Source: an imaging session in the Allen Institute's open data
# Motor cortex when the reward comes anyway: a brain-computer interface run by noise and drift

One neuron in this mouse's motor cortex was supposed to pull a water spout to her mouth. The spout arrived on 230 of 233 trials, even though the task was made almost six times harder along the way. That looks like mastery, but the neuron showed no detectable bursts of activity. Random flicker in its faint fluorescence, and increasingly a slow brightening, were enough to move the spout.

So the cortex probably experienced a different task from the one intended: a cue, a spout that approached by itself, and water for a lick. In that setting two cells with signs of calcium activity brightened with licking, a third dimmed during drinking, and the mouse largely gave up licking the emptied spout. The cellular signals are only a few percent in size, and how far each can be trusted is part of the story.

## The circuit and the task

Layer 2/3 of motor cortex combines sensory input with signals from other cortical areas and the thalamus, and excites the deeper neurons that send commands to the brainstem and spinal cord. A brain-computer interface tests how this network learns by tying reward to one chosen cell, the conditioned neuron. In published work on this task, that cell increased its activity within tens of trials while most of its neighbours changed little. Brief bursts moved the spout, mostly in the last second before reward (Daie et al., 2026, bioRxiv preprint).

Here, 24 hand-picked cells were followed by two-photon imaging at 58 frames per second, 120 µm deep in primary motor cortex, near the top of layer 2/3. The mouse was a female of nearly six months carrying the gene-editing enzyme Cas9. The records do not name the fluorescent indicator, the cell type, any gene edit or her previous training, and they leave unclear which colour of light was measured. I assume that the cells were neurons carrying a calcium indicator.

Each cell's signal includes some light from the tissue around it. The microscope also followed the moving brain in small jumps, which changed a cell's brightness by up to 13%. These jumps are removed from the responses described below, but not from the signal that drove the spout.

Three minutes of rest preceded 49 minutes of task. After each cue, a tone, the spout advanced whenever the conditioned cell's brightness exceeded a threshold, and had 10 seconds to cover 7 mm. A lick then released water. After a pause, once the control signal had stayed low for a fifth of a second, the spout withdrew and the next trial began. Apart from brief stalls, the command sent to the spout matched this cell's flicker frame by frame, which confirms both the identity of the cell and the alignment of imaging with behaviour.

## The conditioned cell did not need to do anything

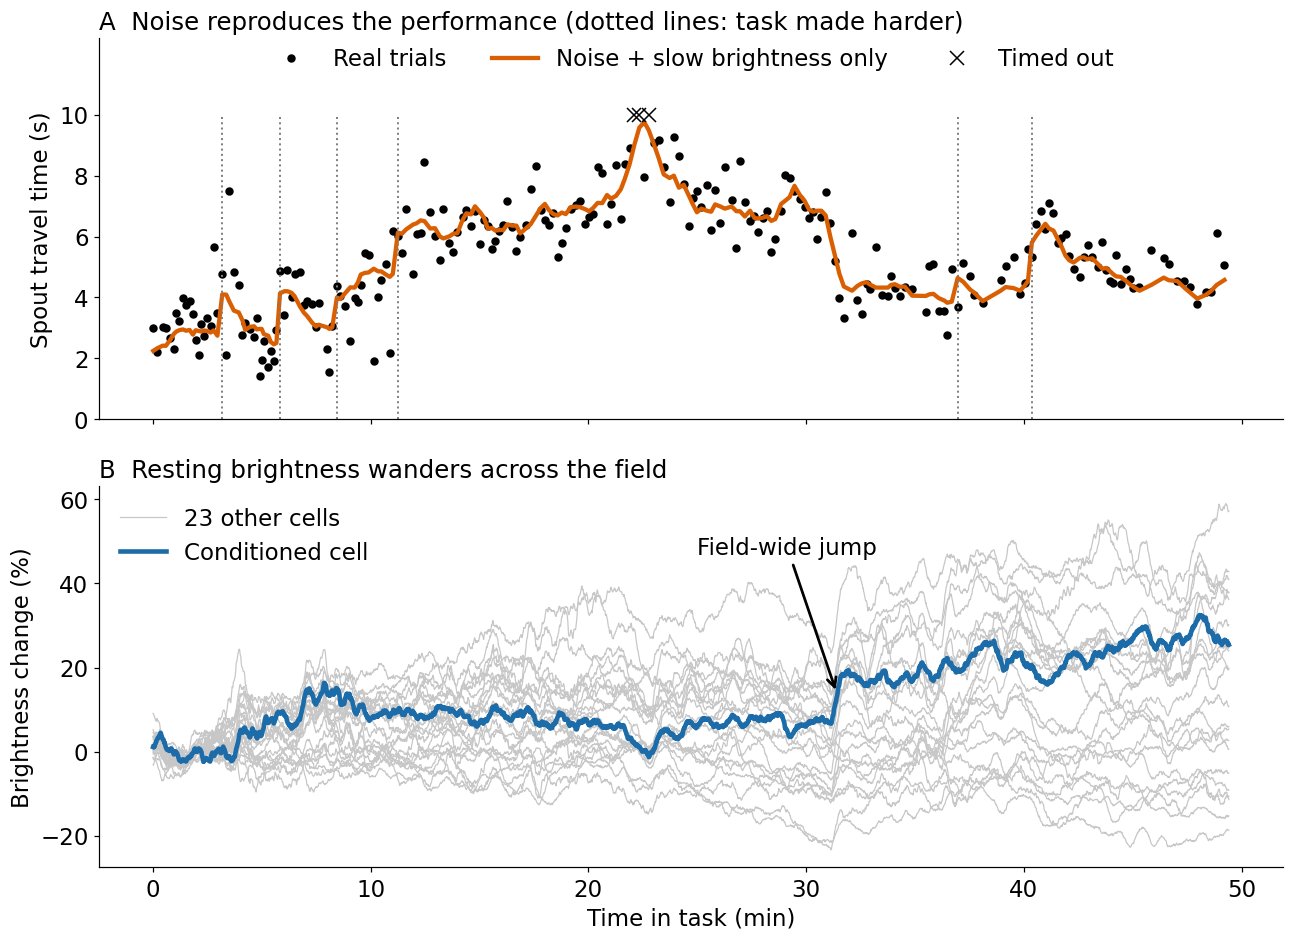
*Spout travel time compared with a simulated cell that has only noise and slow changes in brightness (A), and brightness relative to the first 20 trials (B).*

About 98% of the conditioned cell's variance around its resting level was noise that changed from one frame to the next. Single frames scattered by 20% of its brightness. Across the 24 cells, this noise variance grew in step with mean brightness (r = 0.97), as expected when few photons are collected. In 49 minutes the conditioned cell produced one event shaped like a calcium transient, and its trace turned upside down also produced one.

Noise could move the spout because the threshold at first lay almost exactly at the cell's resting brightness. Every upward flicker pushed the spout forward, and downward flickers did not pull it back. This ratchet turns random variation into steady progress.

A simulated cell with nothing but random noise and the real cell's minute-by-minute brightness succeeded on 232 of 233 trials. Its median travel time was 5.0 seconds, against the real 5.3, and it reproduced the differences between trials (r = 0.89). The real frames, shuffled within each minute, did equally well. The timing of the cell's activity therefore added nothing measurable.

Nor did the cell work harder when it mattered. While the spout was travelling, its fluorescence differed from its running baseline by −0.1 ± 0.3% (all ± values are 95% confidence intervals). In the final second of travel, where learning appears in the published work, it stood 0.8% above baseline in the first third of the session and 0.4% below in the last. The six increases in difficulty drew no extra response to the cue.

The neuron may well have been firing, with spikes too faint to see. But reinforcement can only strengthen a pattern of activity if that pattern changes the outcome. This session says little about whether the circuit could learn, because it gave the circuit almost nothing to learn from.

## A slow brightening imitated learning

Something did change. At its pre-task brightness the conditioned cell would have won all of the first 66 trials but none of the last 37, and in reality it won all 37. Between the start and end of the task it brightened by 24%. By then its resting level stood so far above the threshold that it supplied about 90% of the drive, and would have won those last trials with no flicker at all. Could that be a learned rise in steady firing?

The other cells argue against it. They brightened by a median of 15%, ranging from a 19% loss to a 46% gain, and seven gained more than the conditioned cell. The most striking improvement came in one jump, 31 minutes in, when 21 of the 24 cells became brighter together and the conditioned cell gained 10%. Travel time fell from 6.8 to 4.3 seconds, just as the simulated cell predicts. The image had shifted by a few micrometres in the preceding seconds, so an adjustment of the microscope or a settling of the tissue is the probable cause.

The jump did not even benefit the mouse. A brighter cell less often met the requirement to be quiet before a trial, and the wait from water to the next cue grew from 5.2 to 9.6 seconds. Rewards fell from 4.8 to 3.8 per minute.

One piece is harder to dismiss. The conditioned cell gained 12% in the first ten minutes, when learning would be expected, against a median of 7% in the others. A small rise in steady firing could be hidden in that drift.

## Two cells with calcium-like signals follow licking

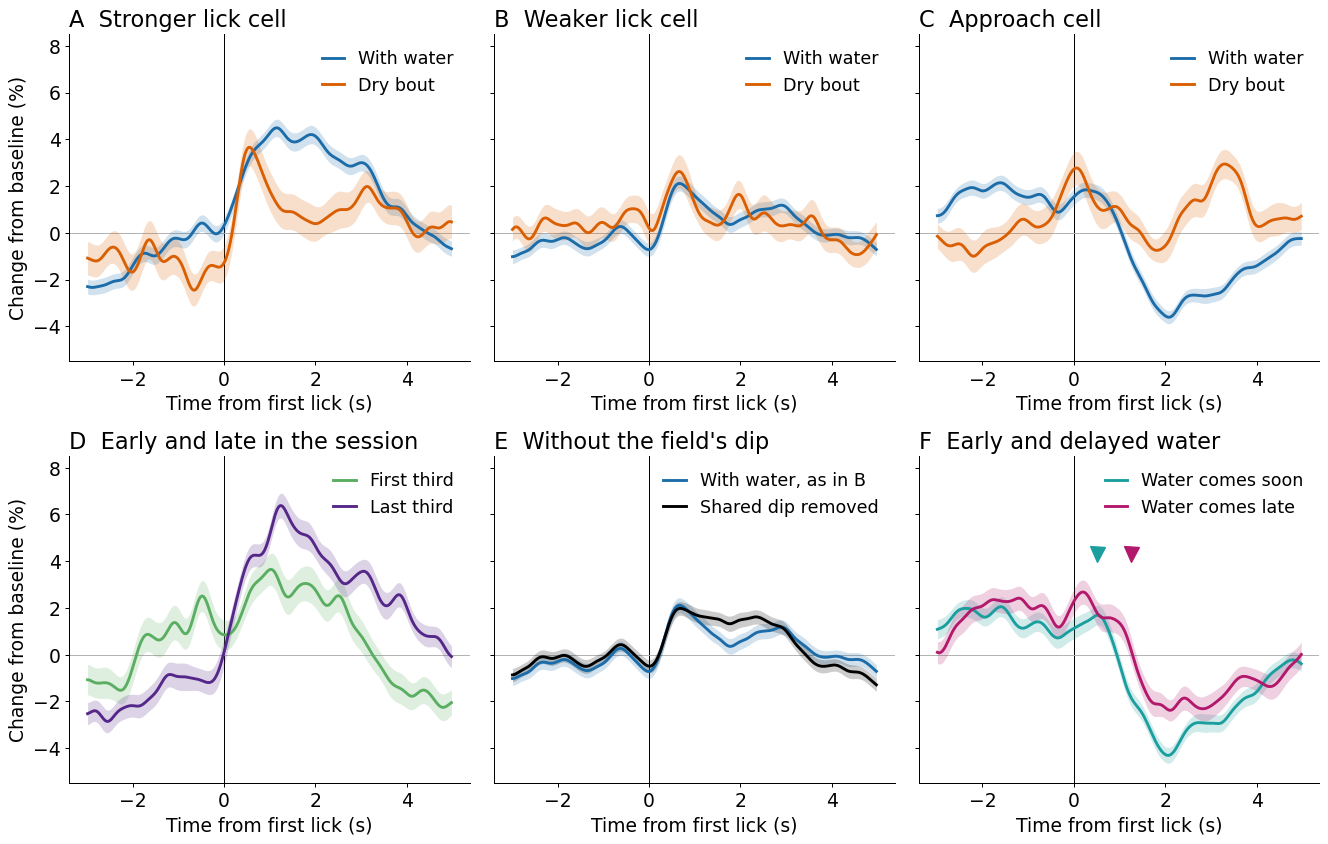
*Each column is one cell. Top: lick bouts with and without water. Bottom, bouts with water only: early and late trials (D), the response with the field's shared dip removed (E), and trials in which water came soon or late after the first lick (F; triangles mark its median time). Shading shows the standard error.*

Only two of the 24 cells had fluctuations that detectably rose faster than they fell, the signature of calcium entering quickly and being cleared slowly. The asymmetry was modest, but it is the best evidence of neural activity in this field, and both cells were tied to licking.

The stronger lick cell brightened as a bout began, peaked about 5% above baseline a second or so later, and faded over the following three to four seconds. Its rise did not need water. In 53 dry bouts, well separated from any reward, it rose by 4.8 ± 1.8% within the first second, compared with 2.6 ± 0.9% in the 229 bouts that ended in water. In the dry bouts, which were shorter, it started lower, reached a similar level and faded sooner.

The weaker lick cell rose by about 1.4% in both kinds of bout, though the dry bouts alone were too few to establish this. Its response looks brief because a dimming of the whole field cuts into it; without that dip it lasted about three seconds. Two other cells rose at least as much at the first lick but lacked the calcium signature.

Once the fluctuation common to the whole field was set aside, the two lick cells were the most strongly correlated of all 276 pairs (r = 0.27, against 0.14 for the next). They remained correlated away from licking (0.20) and during the rest before the task (0.22), although at rest several other pairs were more tightly coupled. Their frame-by-frame noise was nearly independent, so they were not the same patch of image measured twice. They may share an input, or a nearby active dendrite could have contaminated both.

Lick-related neurons are known to be common in mouse motor cortex (Ottenheimer et al., 2023, eLife). These two rose most steeply after the tongue first touched the spout. They could carry touch from the mouth or a copy of the ongoing motor command, and nothing here shows that they start the movement.

## The stronger lick cell shifted from the approach to the lick

In the first third of the session, the stronger lick cell began rising while the spout was still on its way. Just before the first lick it already stood 2.2% above baseline, and the lick added almost nothing (0.2 ± 1.5%). By the last third it stayed about 1% below baseline until contact and then jumped by 4.9 ± 1.2%. The middle third lay between. Early on the cell also rose by about 2% after the cue. Later it did not, and was often still fading from the previous drink.

Early trials were shorter, which crowds the cue and the lick together, but this explains only part of the shift. Among trials of similar length, the step at contact still grew from 2.2% to 5.4%.

A change of focus could scale a response, but would not easily move it in time. My guess is that the movement changed and the cell followed it. An eager mouse may lick the air while the spout is out of reach, which a contact sensor misses, and later wait until the spout is close. The shift is therefore not evidence that the cell's own connections changed.

## A third cell dims during drinking

The approach cell did roughly the opposite. It stayed about 2% above baseline while the spout advanced, then fell by 4.3 ± 0.6% after water, reaching its lowest point about 1.4 seconds later. It fell on 83% of trials and took several seconds to recover.

The fall was much larger in rewarded bouts. Measured from the first lick, the cell dropped by 3.9 ± 0.7% in bouts that ended in water and by only 0.6 ± 1.6% in dry bouts, when it rose briefly and returned to baseline. But dry bouts mostly occurred between trials, without the preceding approach.

Water itself need not be the trigger. When it came about 0.8 seconds later in the bout, the fall came only 0.2 seconds later, and the first lick of a rewarded bout predicted the cell's fluorescence as well as the water did. The spout also stopped moving only a tenth of a second before the water.

This would fit a neuron that fires steadily during the approach and is inhibited, or loses its drive, when the approach gives way to drinking. That mechanism is a guess, because this cell lacked the fast rises of the other two and much of the field dimmed more weakly at the same moment.

Sideways movement of the brain is an unlikely explanation for either the approach cell or the stronger lick cell. On the 28 trials with no detected sideways shift, the first still fell after water, by 3.0%, and the second still rose, by 4.3%. Movement in depth cannot be excluded as firmly.

## The rest of the field dims and recovers together

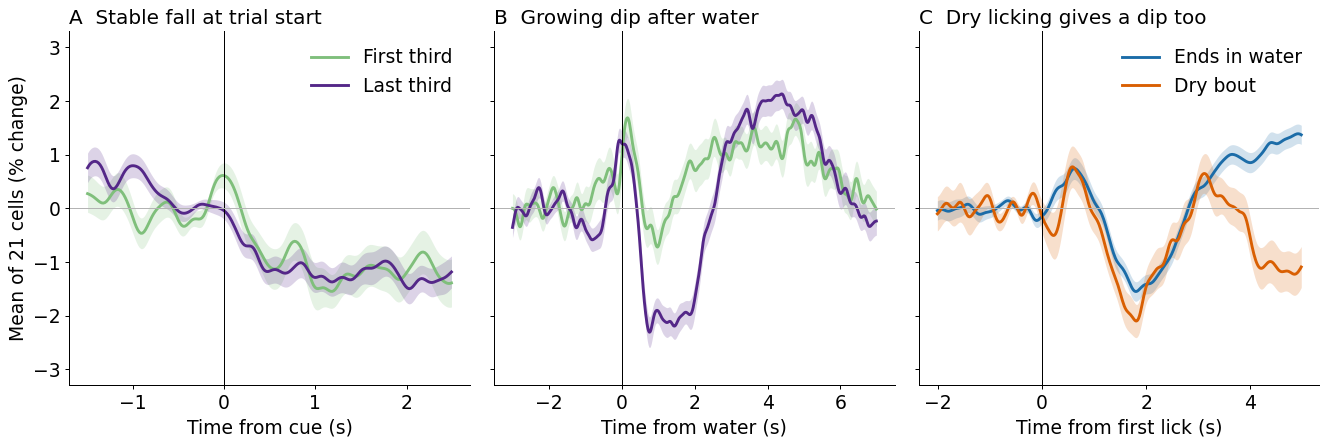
*The average of the remaining 21 cells, including the conditioned cell. Shading shows the standard error.*

The remaining cells mostly carried one shared waveform. They dimmed by 1.2% after the cue, as the spout began to move, with most of the fall complete within half a second. Around water they brightened briefly by 1% and dipped to a minimum one second later. At four to five seconds they stood 1.4% above their level during the approach, mostly because the dimming at the cue had been undone. Of all 24 cells, 13 were reliably dimmer after water than before it, and only the stronger lick cell was reliably brighter. Odd and even trials gave nearly the same pattern across cells (r = 0.96).

The two dips behaved differently over the session. The fall at the cue was constant, at 1.1%, 1.4% and 1.2% in successive thirds. The dip after water, averaged over about a second and a half, grew from about zero in the first third to 2.1% in the last, although drinking bouts lasted about a second throughout. Dry bouts produced as large a dip as rewarded ones, so it accompanies licking and is not a report of reward. Their dip was already 1.4% in the first ten minutes, which suggests that something masked it in early rewarded trials.

It is tempting to read this as inhibition spreading through motor cortex. Reduced activity in the mesh of axons and dendrites around the cells would indeed look this way. But so could blood. Dilating vessels absorb light, and cortical neurons filled with a fluorescent protein that does not sense activity show behaviour-linked changes of about 1% (Yogesh et al., 2025, eLife). The brain also moved during drinking, by about half a micrometre sideways on average and possibly in depth. The shared waveform is reproducible, but this recording cannot assign it to neurons.

## The mouse stopped licking an empty spout

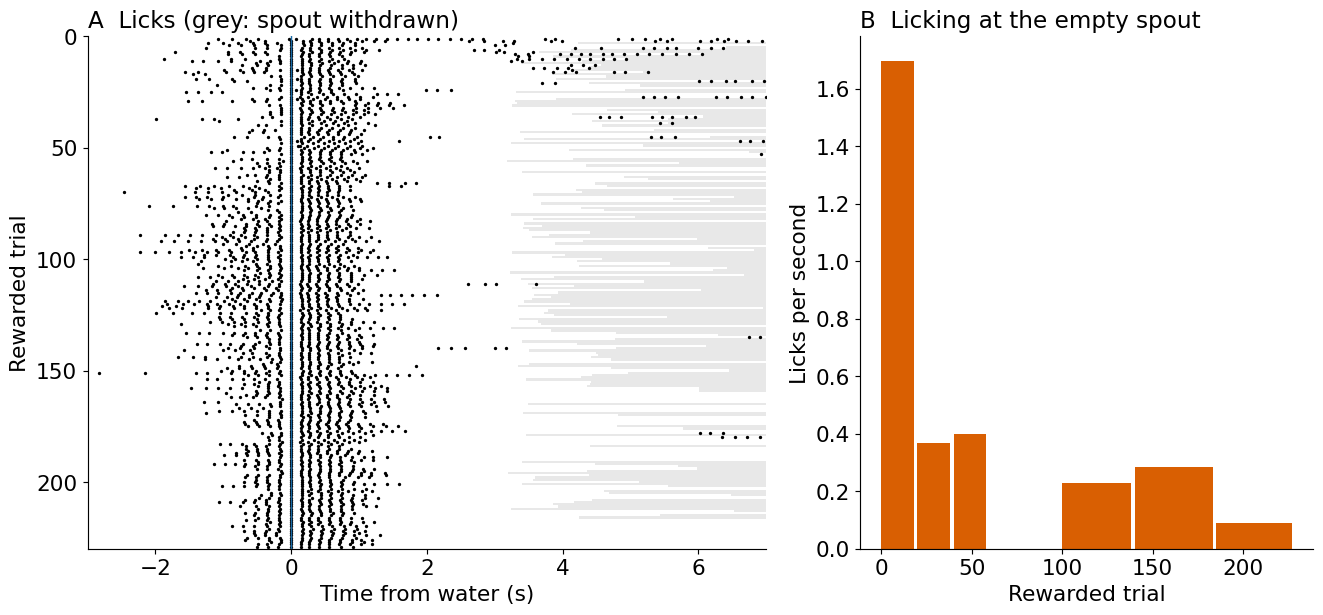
*Every lick around every reward (A), and the lick rate from two seconds after water until the spout withdrew (B). The gap in B is a run of 40 rewards with no such licks.*

The clearest change in behaviour concerned when not to lick. After each reward the spout stayed within reach for several seconds. Over the first 20 rewards the mouse licked it again on 75% of trials, averaging 1.7 licks per second. After the sixtieth reward, ten minutes in, she did so on 11% of trials, averaging 0.16 per second. Most of the decline took place within the first few minutes.

She had not lost interest in water. She collected 229 of the 230 available rewards and was already licking before the spout finished its travel on 94% of them. Her first contact came with about 1 mm to go, whether the trial was fast or slow, partly because that is when the tongue can reach. Her rhythm quickened from 5.9 licks per second before water to 6.8 during drinking.

The probable mechanism is extinction: licks at an approaching spout were paid, and licks at a spout just emptied never were. Easing thirst may have contributed. The stronger lick cell stayed active ahead of contact for several minutes after most of this surplus licking had gone, so the two changes need not share a cause.

## What this session shows

In one mouse on one day, near-perfect interface performance arose with no detectable control by the conditioned neuron. The clearest signals in upper layer 2/3 came around the act that still mattered, collecting the water: two cells followed licking, and one distinguished the approach from drinking. Those three were singled out after the fact from a small, faint sample, so they are examples and give no estimate of how common such cells are. The quietness of the other 21 should not be taken for silence, or for an effect of gene editing.

